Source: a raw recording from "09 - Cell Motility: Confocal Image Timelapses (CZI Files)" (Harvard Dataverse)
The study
Live cells carrying a constitutive red reporter were imaged hourly in hydrogels (3D culture inferred) in four sessions. Conditions are Control, Stiff and CondMed, inferred to mean untreated, gel stiffening and conditioned medium, each with three gels and three fields per gel. Species, cell type, gel composition, treatment timing and dose are not stated.

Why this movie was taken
It is one of many recordings made for tracking cell motility; this is Stiff, gel 1, field 3, last session. Left (grey): red reporter, maximum projection of 27 planes (nominal step 5.67 µm). Right: the same signal in red over brightfield, middle plane only, used by the authors to track gel drift. Ten frames, 1 h apart, labelled hours 65-74 (possibly up to 1 h earlier; what hour 0 marks is unknown). The field is 639 µm wide, 1.07 µm/pixel; no clock or scale bar is printed. Projection hides depth movement, the brightest parts saturate, and drift in xy and focus is uncorrected, so shared motion is gel or stage drift, and cells may brighten or fade by changing depth. Brightfield also shows objects outside the imaged depth; the large round outlines are unidentified.

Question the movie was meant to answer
Do the cells change position or shape over these hours in the Stiff condition, beyond any drift of the field?

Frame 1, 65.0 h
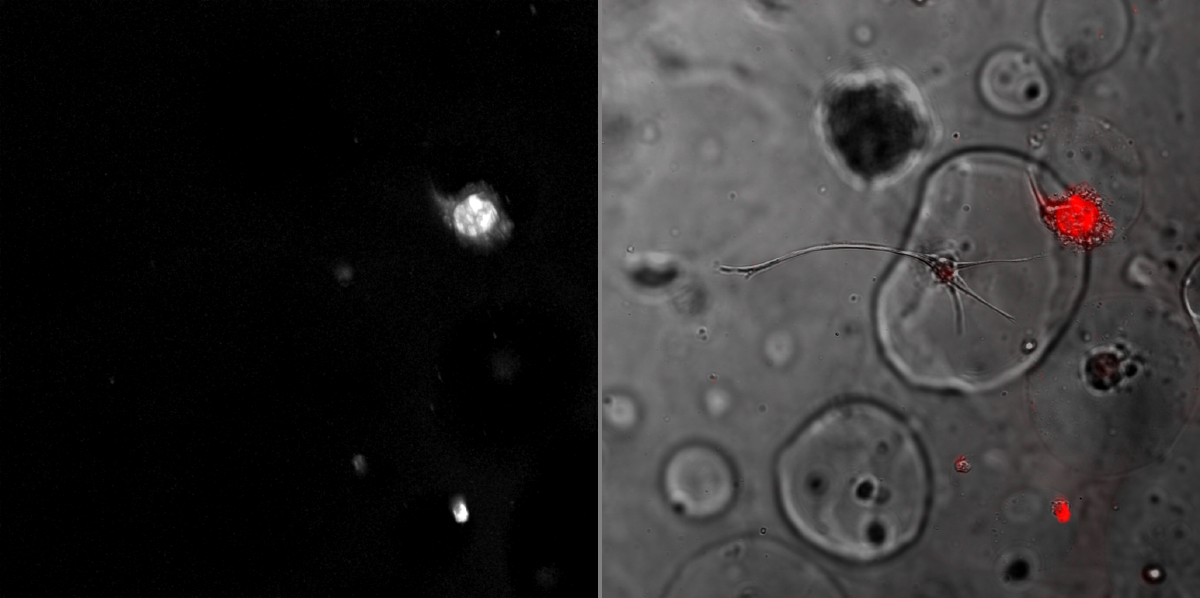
These are living cells that constitutively make a red reporter, apparently embedded in a hydrogel, so the signal marks cells rather than any particular activity. In 3D gels generally, a cell moves by extending actin- or microtubule-supported processes, gripping the matrix and pulling with actomyosin, and its body advances only if the mesh yields, is degraded or has gaps. Stiffening can improve grip yet also confine the cell; this movie asks which cells still move or reshape at this late stage.

At 65 h the cells are in very different states. One dim cell is strongly stellate: its small body sends out several thin processes, the longest about 240 µm with a forked tip, so it has already explored far beyond its body. Such thin arms could be probing, anchoring or long-stable; one frame cannot tell. Its neighbour, much brighter, has a broad body, roughly 70 µm across with its fringe and about 40 µm in its brightest core, and a tapered process. The granular fringe could be blebs, short protrusions or shed debris, and the body may be more than one cell. Elsewhere, a dark, rounded, weakly labelled cell and small compact reporter-positive bodies lack visible arms, and are perhaps inactive, dying or fragments. The large round outlines, possibly gel inclusions or voids, carry little reporter.

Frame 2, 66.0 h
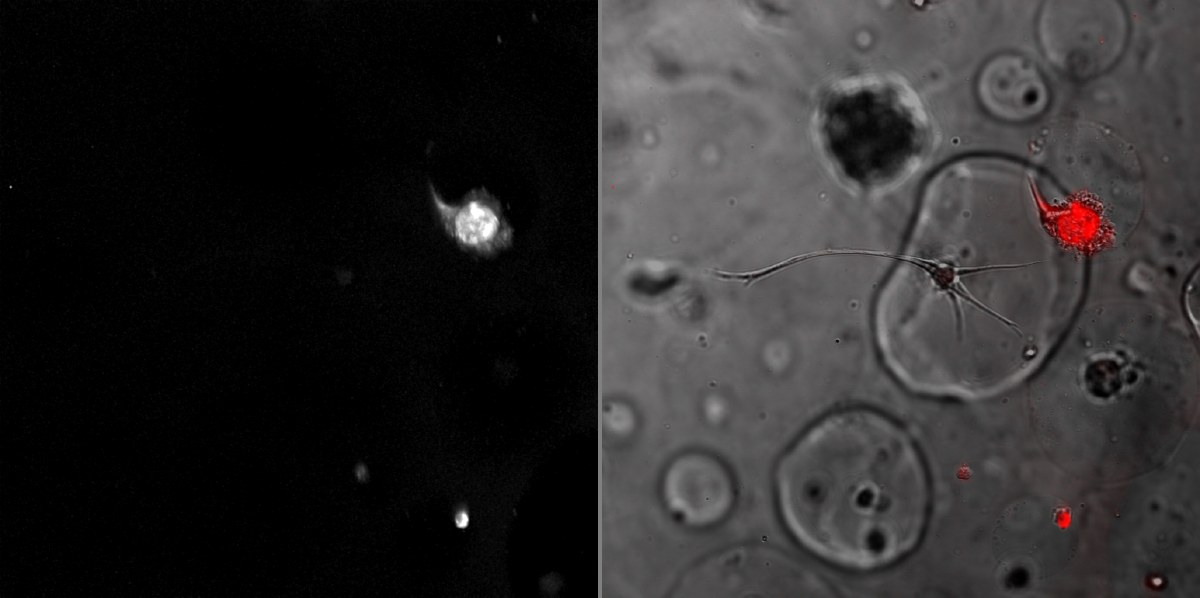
Over this hour the stellate cell pushes a fine tip out of one arm while its body stays put. The body moves only with the roughly 6-8 µm drift shared by nearby outlines and compact bodies, but one arm on the side away from the long process, the one pointing at a small bead-like object, now ends some 12-15 µm farther out, within about 10 µm of that object. Its thicker shaft has not lengthened; the gain is a thin extension set slightly to one side of the old end. That suggests local actin-driven tip growth, without enough net pull to move the body, although a thin tip entering focus could contribute. Beyond its fork, the long process's tip appears about 5 µm farther out while the side branch holds its place, a gain small enough for focus alone to explain.

The bright cell's body also follows the drift. Its tapered process carries clearly more reporter and can be traced farther in the projection, although brightfield already showed much of it. Cytoplasm may be filling it, but the stellate and dark, rounded cells dim simultaneously and by a similar fraction, so a depth shift is the likelier reading.

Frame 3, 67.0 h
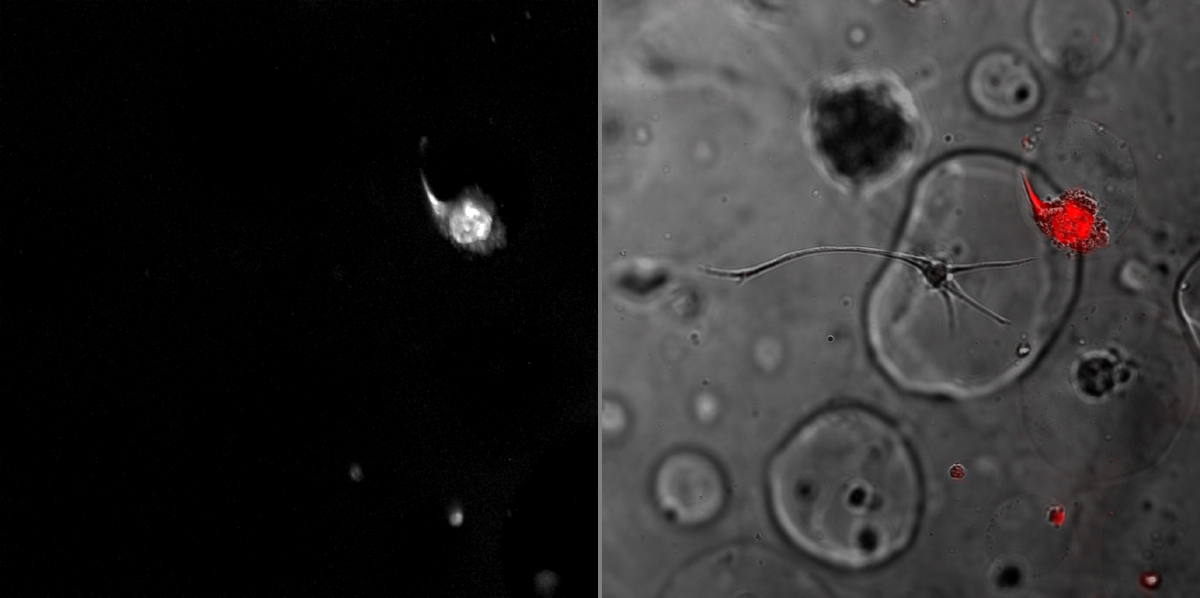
The stellate cell's fine tip, extended last hour toward the bead-like object, is no longer visible. The arm again ends at its thicker shaft, about 10-12 µm nearer the cell body, and the gap to the object has widened by a similar amount. A thin probe that found no firm grip would be drawn back like this, by actin disassembly and actomyosin pull. The arm looks blunter and thicker, but so do the cell's other processes and a small particle lying free in the gel, so that change is focus rather than cytoplasm drawn inward, and focus may hide some of the tip too. The long process keeps its reach beyond the fork, and the side branch holds. The arm opposite it is also unchanged.

Neither main cell body advances: both follow the roughly 8 µm shared drift. The bright cell's tapered process keeps its length but gains reporter, as does a small body beyond its visible tip. Cytoplasmic filling is possible, but the stellate and dark, rounded cells have now lost nearly all visible reporter while another compact body brightens. Gain in some objects and loss in others fits a shift of the imaged depth better than a change in the process itself.

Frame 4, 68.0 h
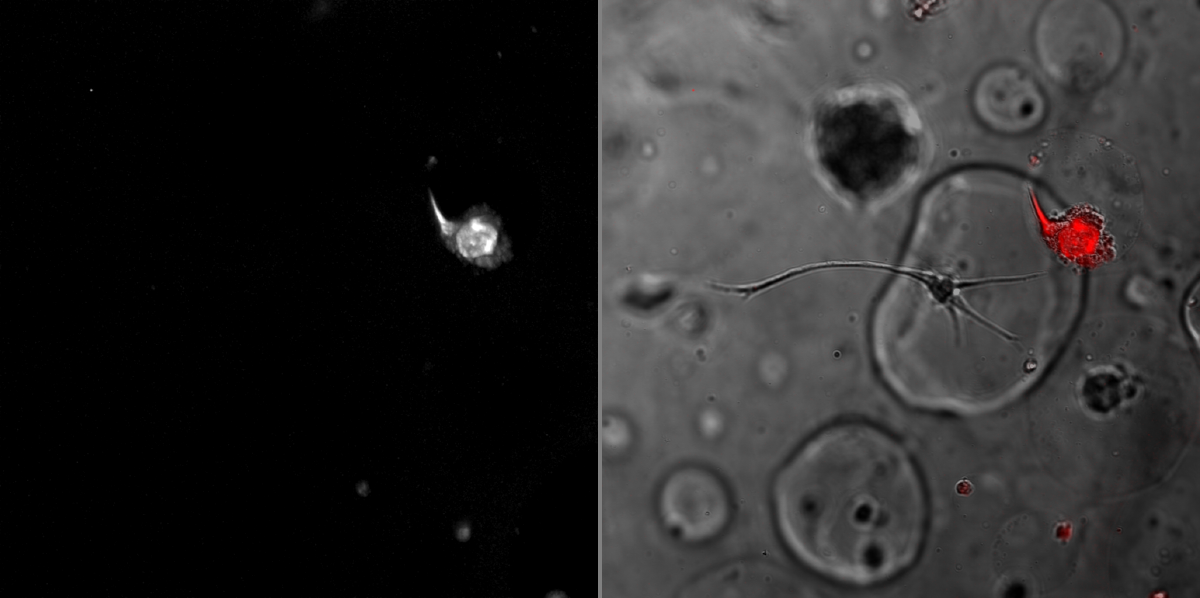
The cells mostly hold their ground this hour, even though the whole field shifts about 17 µm, more than twice the earlier hourly drift. The bead-like object, the round outlines, the compact bodies and both main cell bodies all travel together, leaving no clear migration by either cell.

The stellate cell shows a fine tip again on the arm pointing toward the bead. Its shaft keeps its length, and a faint extension of about 10-12 µm lies beyond last hour's blunt end, along the same line as the tip seen at 66 h. This may be a new actin-driven probe reusing the earlier path, or the same thin tip returning to focus. The other arms, including the long forked process, keep nearly the same reach. The cell's reporter has now sunk into the background even though brightfield still shows the cell whole.

The bright cell's process also keeps its length. The small body beyond it looks brighter and more compact, with a clear gap between them. That gap was already there last hour and stands out more now because the weak background has faded, so the cell gives no sign of a strand breaking.

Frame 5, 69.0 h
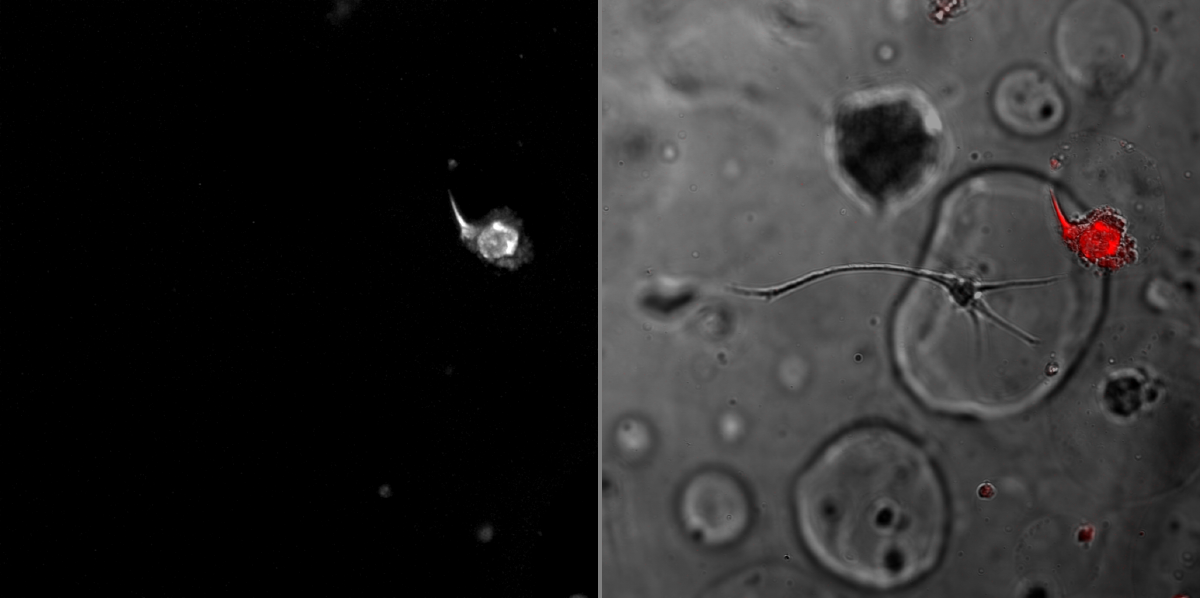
The cells have largely settled this hour: neither main body migrates, and the shared drift, about 22 µm, carries cells, bead-like object and round outlines together.

The stellate cell keeps the shaft of its bead-facing arm at full length, but the faint fine tip seen last hour is gone, leaving the blunt end. If that tip was real, it was a short-lived actin probe that failed to find or hold an attachment; a slight focus change would look the same. The long forked process and the opposite arm keep their reach, so the shafts are behaving as stable structures, probably microtubule-supported, with activity confined to their ends. Nothing yet shows traction strong enough to move the body.

The bright cell's process and granular fringe also keep their shape, and the gap to the small body beyond persists. That body follows the drift rather than being drawn in, which gives no sign of a contracting link between them.

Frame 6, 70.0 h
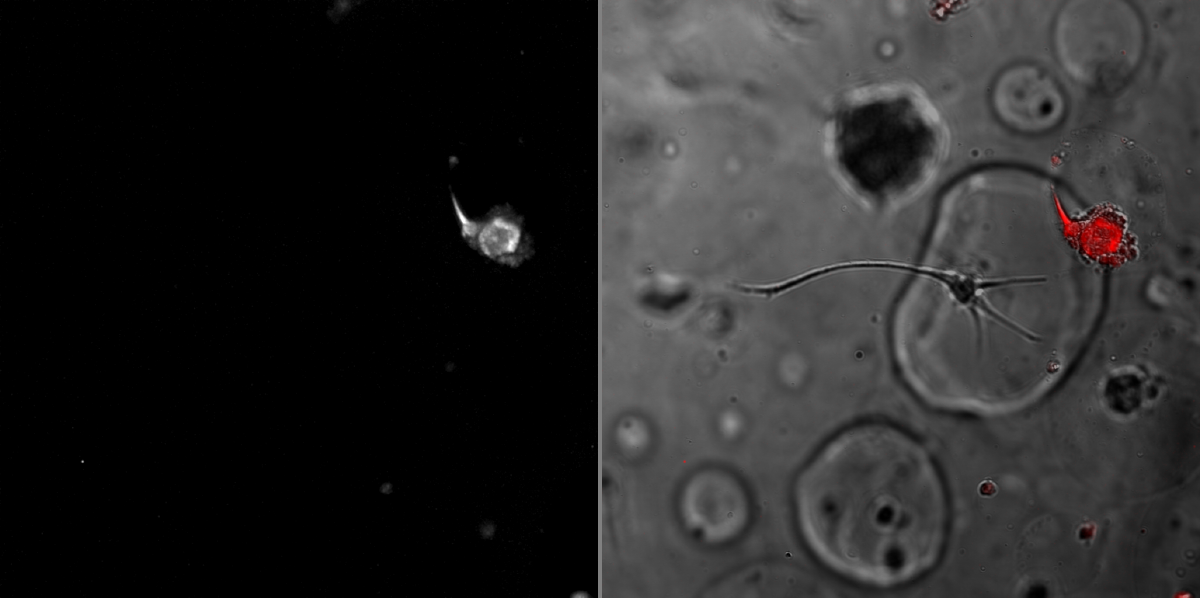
The stellate cell now withdraws the arm opposite its long process. Relative to the cell body, the tip ends roughly 10-20 µm nearer, and a tapered point has given way to a blunt end. The shaft itself is about 12 µm shorter, so this is more than a faint tip lost from focus. It is probably the retracting half of the probing cycle: tip adhesions weaken, actin there disassembles, and actomyosin draws the arm in. A faint dark spot remains in the gel about 10 µm beyond the new end, on the arm's former path, and may be a fragment or a bit of adherent membrane left behind. The bead-facing arm keeps its length, so the cell controls its arms individually rather than retracting as a whole. The long forked process also keeps nearly its full reach. The previous note's description of the shafts as stable therefore no longer fits this arm.

The shared drift is only about 3-4 µm this hour. Both cell bodies follow it, so the retraction produces no visible migration. The bright cell keeps its body and process shape, with no net gain of reporter in the process.

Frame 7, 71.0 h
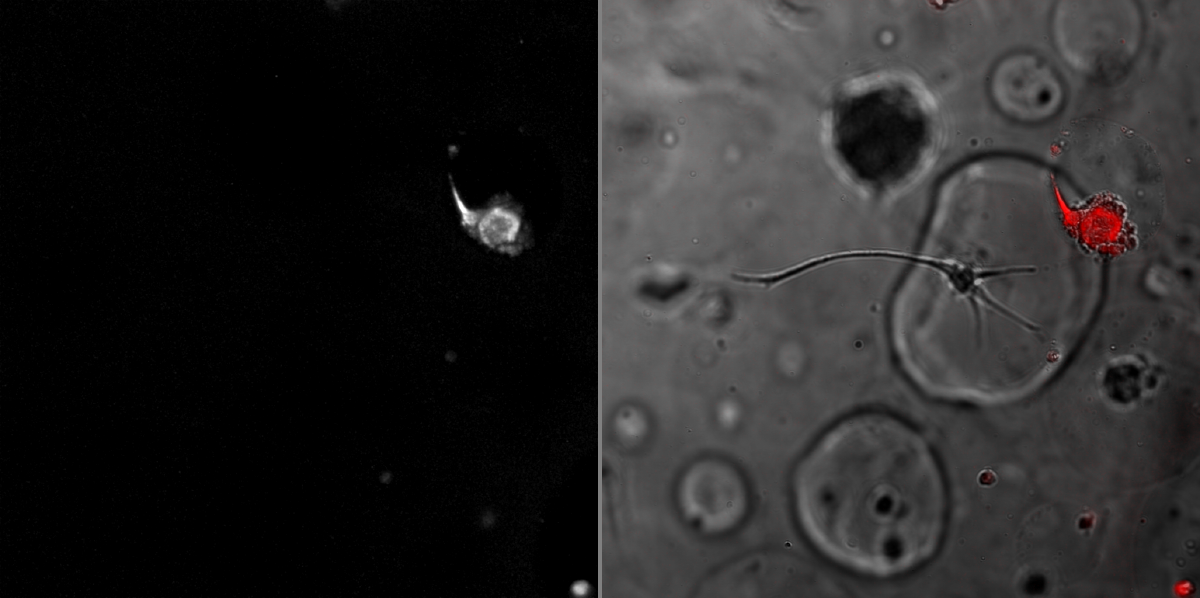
The stellate cell goes on withdrawing the arm opposite its long process. Measured from the cell body, this arm is about 11 µm shorter and keeps its blunt end, close to last hour's loss of shaft. A small dark spot is left in the gel where the tip stood an hour ago, in line with the fainter one farther out, so the arm is leaving material on its former path. Migrating cells in culture leave retraction fibres that carry vesicles of about 2 µm at tips and branch points (PMC9786993); whether these spots are such remnants is a guess. The withdrawal probably combines adhesion release with actomyosin pull as the microtubule core is dismantled; in dendritic cells, local microtubule loss is enough to make a protrusion retract (PMC7265309).

The bead-facing arm keeps its main shaft length, but a fine tip again appears beyond its blunt end, along the same line as at 68 h. This could be renewed actin-driven probing of one path, or the tip returning to focus. The long forked process holds its reach. The cell therefore regulates its arms separately, and losing one does not shift the body.

Both main cell bodies follow the shared drift of about 11 µm, so neither migrates. The bright cell's process keeps its length; reporter rises slightly in the cell, its process and the surrounding background together, which points to imaging rather than blebbing.

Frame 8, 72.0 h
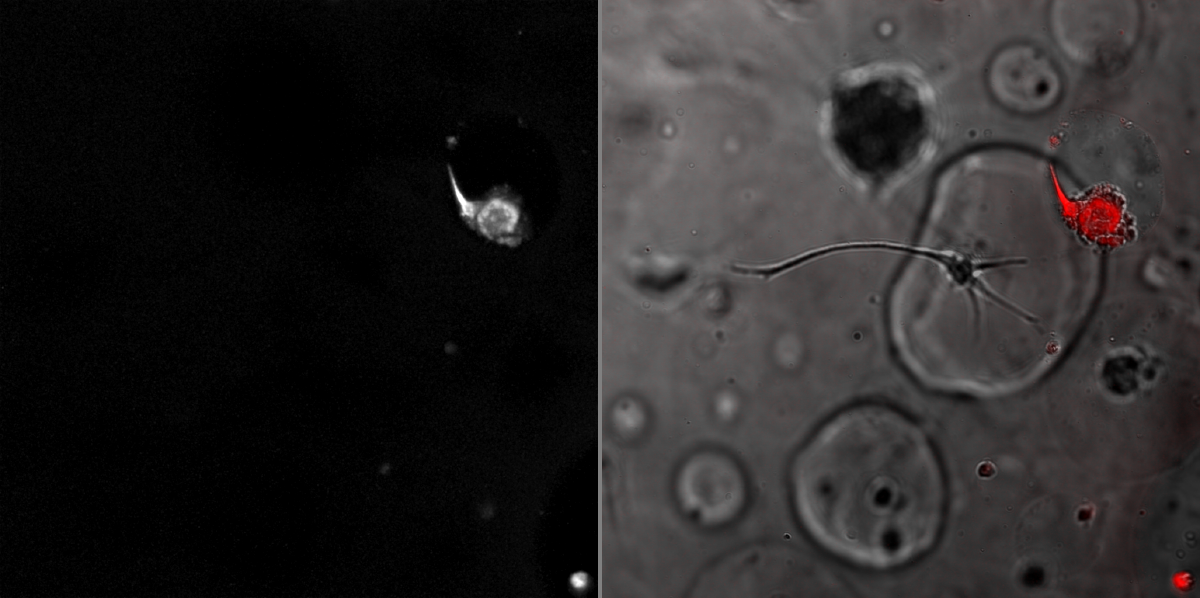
The stellate cell keeps withdrawing the arm opposite its long process, for a third hour. Measured from the cell body, this arm is about 9 µm shorter, close to last hour's loss, and still ends bluntly. A stretched arm that simply lost its grip would probably recoil within minutes, so hour-scale shortening better suits gradual dismantling of the shaft, with microtubules and adhesions removed as actomyosin draws it in, although hourly frames cannot exclude brief jerks. Beyond the blunt end the spots left in the gel at earlier tip positions are fainter but stay in place, as expected of detached membrane or a retraction fibre rather than part of the moving arm.

The bead-facing arm keeps its length and its faint tip, so this tip has outlasted the one at 68 h, and the long process holds its reach. The body follows the roughly 9 µm shared drift, so the retraction does not move it.

The bright cell is also static. More reporter shows along its process and in the small body beyond, but the background between cells brightens in the same hour, so this need not be added cytoplasm. The process curves along the rim of a round outline whose inside stays dark, and that boundary may guide it.

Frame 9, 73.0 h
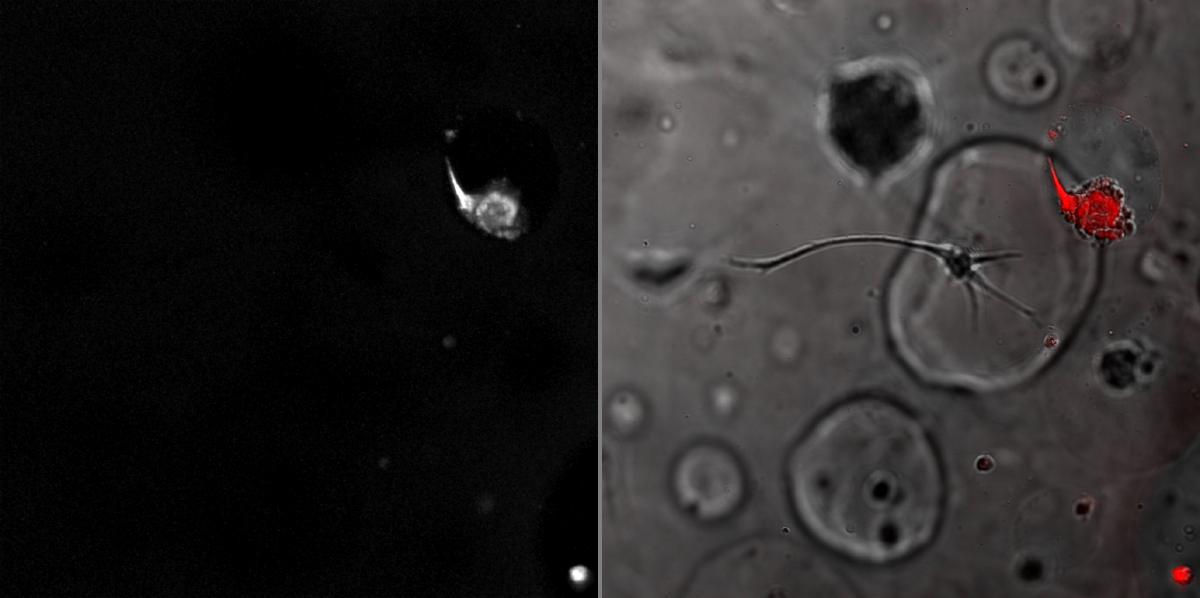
The stellate cell's withdrawal of the arm opposite its long process seems to be slowing. Measured from the body, this arm loses only about 4 µm, roughly half the loss of each of the previous two hours and close to what one frame can resolve. It has not re-extended, and its end stays blunt. One guess is that dismantling has reached a sturdier, better-anchored part of the shaft near the body; waning contractile pull or a small focus change could look the same.

The bead-facing arm keeps its faint fine tip for another hour, still short of the bead-like object. This persistence suits a stabilised thin extension better than a fleeting probe, though its growth has paused. The long process also holds its reach.

Both main cell bodies follow the shared drift of about 7 µm, so neither migrates. The bright cell's process and granular fringe are essentially unchanged, and the small body beyond the process stays separate, with no sign of traction.

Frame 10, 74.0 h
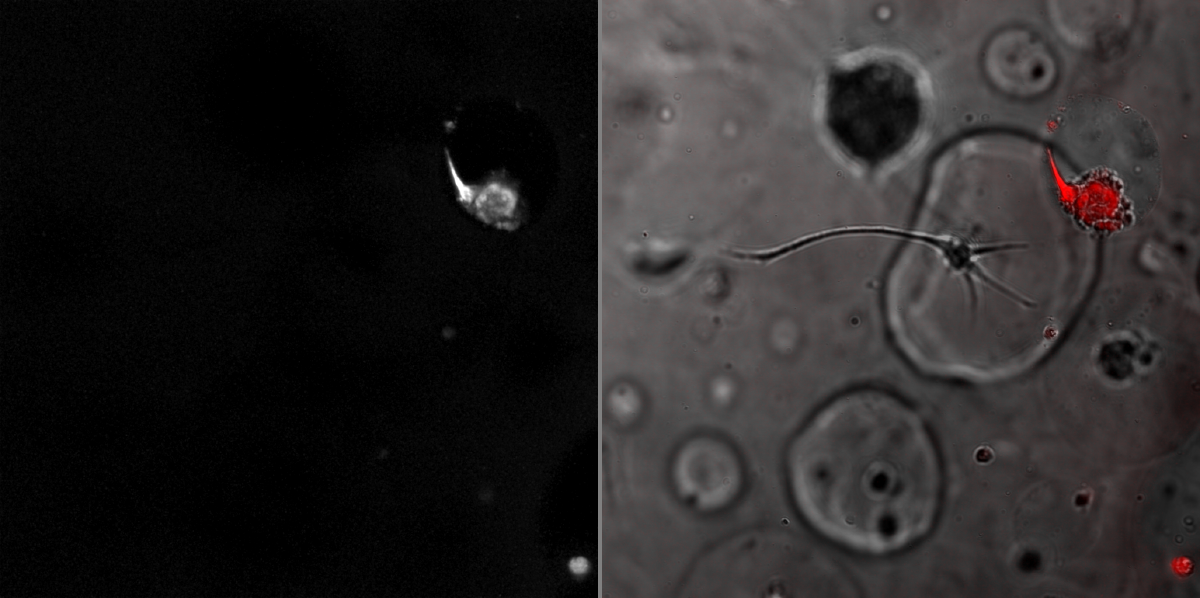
The stellate cell has stopped withdrawing the arm opposite its long process and seems to re-extend it slightly. Measured from the body, the tip is about 5-7 µm farther out, so this site may have switched from actomyosin-driven retraction back to actin-driven growth. The gain is small, however, and a finer end coming into focus could mimic it.

The bead-facing arm keeps its shaft, but its faint fine tip has disappeared, leaving the blunt end. This weakens last hour's suggestion of a stabilised extension; the tip was either another temporary probe or is now out of focus. The long process keeps its reach beyond the fork, with its last few micrometres fainter but no longer.

Both main cell bodies follow the roughly 10 µm shared drift, and the bright cell's process and fringe hold their shape. Over these nine hours, the stellate cell therefore reshapes its arms without clear migration. One remodelling cell in one field cannot show whether stiffening limits movement.

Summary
Cells in a 3D gel generally move by extending processes, gripping the matrix and pulling with actomyosin, and the body advances only if the mesh lets it pass. Here the stellate cell shows process activity without that advance. Its bead-facing arm keeps a shaft of about 90 µm throughout, but a fine tip of 10-15 µm appears beyond it at 66 h, again at 68 h and again at 71-73 h. The arm opposite its long process withdraws between 69 and 73 h, losing about 35 µm of shaft at roughly 10 µm per hour before slowing, leaves small spots on its former path, and perhaps regrows 5-7 µm by 74 h. The long process keeps its reach, so the arms behave independently. Local actin growth, adhesion loss and actomyosin retraction probably explain this, with microtubules holding the longer shafts as they do in protrusions of cancer cells in 3D collagen (PMC5893312), though none is labelled here. The bright cell keeps its tapered process and granular fringe. Compact bodies and the dark, rounded cell show no arms. Shared drift, up to about 22 µm per hour, dominates displacement.

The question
The movie answers this partly. Shape clearly changes in one cell: between 69 and 73 h the stellate cell's arm opposite the long process shortens while its body and neighbouring shafts keep their length, which drift cannot produce. The fine tip changes on the bead-facing arm are less certain. Neither main cell body clearly migrates. Much of the shared drift is probably stage motion, because fields in separate control gels also move some 20 µm or more in the same direction at about the same hours. It is not perfectly uniform: over nine hours the bright cell shifts only about 3-4 µm relative to the stellate cell, while the round outline beside it shifts about 6 µm and objects on the far side move 10-15 µm the other way, so smooth gel deformation or depth-dependent drift explains it better than migration. Movement in depth is unresolved. In two control fields the large spread cells also look largely stationary over these hours, so these few fields give no evidence of a stiffening effect either way.

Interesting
The stellate cell and the dark, rounded cell lose nearly all visible reporter together between 65 and 68 h, while the bead-like object, the small body beyond the bright cell's process and another compact body brighten. Bleaching or reporter loss cannot explain the gains, and brightfield focus drifts over the same hours: arms and free particles thicken alike. A shift of the imaged depth is therefore the simplest reading, although a projection as deep as stated should still contain a cell near its middle plane. I am confident of the opposite trends, moderately of the cause. Raw stacks with plane depths would settle it. Tracking by reporter alone would miss this cell, which keeps remodelling after its signal is gone.

The bead-facing arm's fine tip reappears along the same line each time, and it comes and goes while the focus of nearby particles changes only gradually. The cell may be probing repeatedly along one path, perhaps a track it opened earlier. Likewise, the spots left by the retracting arm may be adhesive membrane remnants, similar to retraction fibres with vesicles in cultured cells (PMC9786993). Confidence is moderate for the positions, low for the identities. Membrane and actin labels imaged every few minutes in depth would test both.

The bright cell's process, body and the small body beyond it all lie along the rim of one round outline, whose inside excludes the weak background signal, as round regions in another field of this gel also do. An interface may guide or hold the cell. The association is clear in projection, guidance speculative. Labelling the gel and tracking cells beside and away from such rims would test it.

